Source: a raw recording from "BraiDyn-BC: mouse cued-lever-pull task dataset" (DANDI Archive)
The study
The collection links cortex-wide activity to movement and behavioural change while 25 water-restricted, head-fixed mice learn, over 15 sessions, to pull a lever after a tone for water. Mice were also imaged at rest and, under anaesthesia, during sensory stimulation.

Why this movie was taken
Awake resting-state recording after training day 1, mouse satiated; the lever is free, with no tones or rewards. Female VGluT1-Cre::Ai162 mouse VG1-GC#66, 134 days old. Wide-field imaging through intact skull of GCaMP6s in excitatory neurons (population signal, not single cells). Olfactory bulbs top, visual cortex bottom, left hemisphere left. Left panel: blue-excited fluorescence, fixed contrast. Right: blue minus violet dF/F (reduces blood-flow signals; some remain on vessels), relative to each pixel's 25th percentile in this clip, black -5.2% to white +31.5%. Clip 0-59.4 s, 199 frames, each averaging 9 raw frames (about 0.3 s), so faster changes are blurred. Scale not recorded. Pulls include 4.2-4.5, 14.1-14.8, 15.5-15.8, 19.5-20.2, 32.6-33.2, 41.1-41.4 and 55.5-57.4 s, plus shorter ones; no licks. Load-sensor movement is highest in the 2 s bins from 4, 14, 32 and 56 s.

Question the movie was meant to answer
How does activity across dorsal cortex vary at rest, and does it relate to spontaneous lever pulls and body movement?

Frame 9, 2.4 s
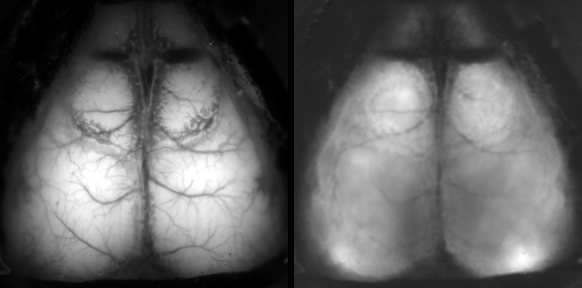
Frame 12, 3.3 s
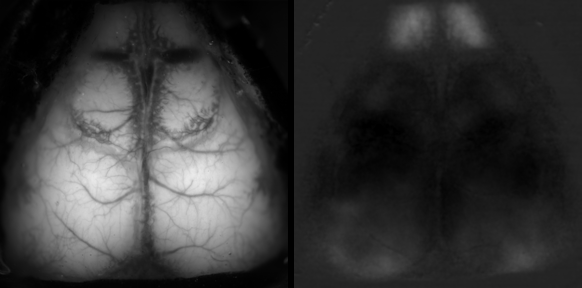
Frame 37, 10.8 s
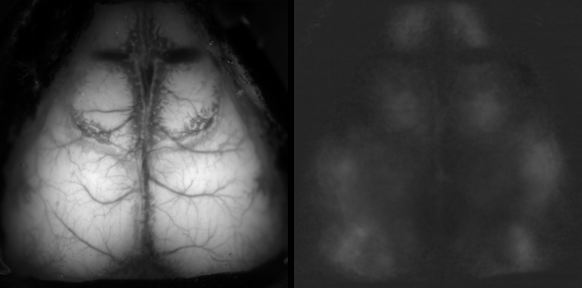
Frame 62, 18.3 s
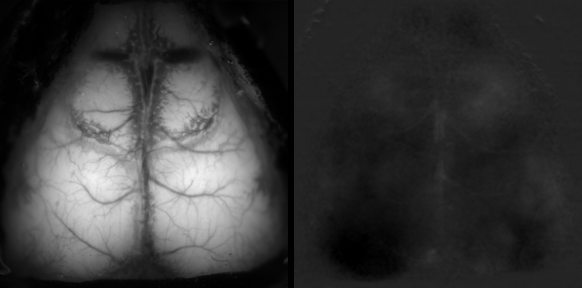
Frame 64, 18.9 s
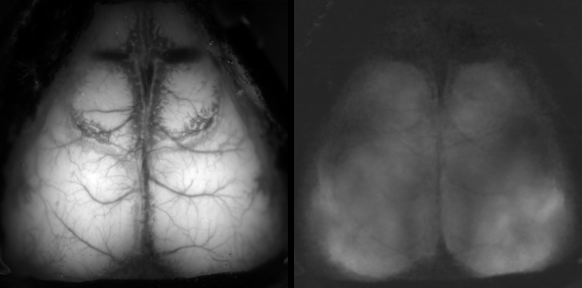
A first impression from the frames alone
Brief cortex-wide bursts coincide with momentary lever deflections rather than large movements. Seen: seven strong bursts (2.4, 18.9-19.2, 28.2, 40.5, 44.4, 45.9, 49.5 s) recruit almost all cortex and lose most of their signal within about 0.6-0.9 s. Six fall within about a frame of a momentary pull while body load is usually low. Longer pulls with high load instead show limb-visual patterns. Known: ordinary movement recruits cortex widely, and some GCaMP6 lines have interictal-like events, usually anterolateral and seldom visual. Inference: an arousal jerk or startle could drive both cortex and limb, or a synchronous discharge could twitch the limb. Recruitment at 18.6-18.9 s before the 19.2 s deflection disfavours pure reafference for that burst. The burst without a pull (44.4 s) and brief pulls without bursts show that the link is loose.

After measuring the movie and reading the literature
Brief cortex-wide flashes, often with lever twitches
In one quiet mouse, most of the visible cortex lit up for under half a second seven times in a minute, six of them close to a momentary lever movement; similar flashes in other clips mostly came without one, so the link to the limb is shown only for this minute.

Two limits come first. The tests that would settle cause (30 Hz frames with full-rate lever and load, face and paw video, LFP) could not be run, and the lever link did not replicate: only 2 of 12 bursts in the other movies lie near a pull, both in #117, and #130 had too few brief pulls to test it.

What is seen is solid. In this resting mouse the mean cortical signal jumps to 16-22% dF/F seven times in a minute, rising over at least 89% of cortical pixels. Modelled width is 0.1-0.5 s. Uncorrected blue fluorescence shows the same jumps, image shift is under 0.05 pixel, and the olfactory bulb barely joins, so correction, motion and lamp flicker did not produce them. Averaging nine frames blurs and lowers bursts and hides their order, but cannot create them. The excerpt is one minute of ten, so rates may not be typical.

Six of seven bursts fall within 0.31 s of a momentary pull, more than any shift of a second or more, and this survives five thresholds and three tolerances. Yet five of twelve brief pulls have no burst. Only one burst (19.2 s) clearly starts before its pull, by 0.06-0.22 s, and the lever registers a threshold crossing, so true limb onset could be earlier.

The contrast with large movements is narrower than first claimed. None of seven sustained pulls here recruits 90% of cortex, but five in three other clips do, and a near-burst at 15.6 s falls in a long, high-load pull. Load during bursts is not significantly low (p 0.10-0.33), and 2 s means would hide a jerk.

I marginally prefer endogenous quiet-state bursts with an occasional twitch (about 40%) over ordinary twitch- or startle-linked activation (about 38%); the data do not separate them. Interictal-like discharge (about 18%) is open. Size, symmetry and rate resemble Steinmetz et al., the nearest paper opened, and bursts in #130 and #117 often spare posterior cortex as theirs do. But maps vary, posterior cortex rises in all seven main bursts, and the dataset paper reports no aberrant events, citing a plot I could not view.

What remains new is small: lever timing in one mouse-minute, with visual areas included. Its use is practical: such bursts could dominate resting correlations, and videos already in the dataset could show whether the body moves first.

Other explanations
1. Ordinary twitch-, whisk- or startle-linked activation: about 38%. For: 6 of 7 near a brief pull; in the paper's example task session forepaws and nose move before pull onset; spontaneous whisks occur with whole-body twitches; 5 sustained pulls across three clips reach 90% of cortex. Against: 5 of 12 brief pulls in the main clip have no burst; 10 of 12 bursts elsewhere have no nearby pull, though unseen movement could explain them.

2. Interictal-like discharge linked to widespread GCaMP6s expression: about 18%. For: >10% dF/F, bilateral, 7 per minute in the main clip; #130 at 8.4 s rises 41% anteriorly against 4% posteriorly, and 3 of 4 in #117 also largely spare posterior cortex, as Steinmetz et al. describe. Against: varied maps; posterior cortex rises at least 11% in 7 of 7 main bursts; the dataset authors report no such events; Steinmetz saw 0/7 in Slc17a7;Ai95 and 1/5 in Slc17a7;Camk2a-tTA;Ai93 and no obvious behavioural sign.

3. Sensory return from the limb as sole cause: about 3%. Against: earlier onset at 19.2 s, bursts without pulls, pulls without bursts.

4. Motion, lamp, blood-flow or averaging artefact making the bursts: about 1% (checks).

5. Chance alignment: unlikely in this clip, but the pairing was noticed first and tested on the same minute.

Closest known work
Nearest: PMC5604087 (Steinmetz 2017, opened). Same: brief, >10% dF/F, bilateral events over large areas at >0.1 Hz. Differs: stereotyped within a recording, supported by LFP, usually antero-lateral and weak in visual cortex, no obvious behavioural sign; Ai162 not in its table. Left as new: only the timing with brief lever pulls in one clip, and visual areas taking part.

PMC13326863 (opened in part). Same: spontaneous whisks with subtle whole-body twitches and pupil dilation. Differs: two-photon auditory cortex, no lever, no cortex-wide map.

PMC9671502 (opened in part). Same: wide-field activity around self-initiated lever pulls and spontaneous limb movements. Differs: activity seconds before movement, not brief bursts.

PMC12307678 (opened): task-aligned activity; denies aberrant events.

PMC9722264 and PMC5444901 (abstracts only): burst-like or up/down activity depending on state; no limb link in the abstracts.

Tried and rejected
Not supported: registration shift, duplicate frames, violet-subtraction artefact, lamp change; long-pull link in the main clip (1 of 7); a single burst map; significantly low load during bursts; the claim that sustained movement never recruits all cortex (5 of 56 sustained pulls reach 90%); the lever link in other movies (2 of 12). The onset-fit script first crashed partway and was rerun corrected. Not possible here: 30 Hz onset order, full-rate load and lever, face or pupil video, LFP, Fig. S2. Searches for Ai162 epileptiform events, myoclonic twitch with wide-field imaging and global quiet-state bursts found no direct match.

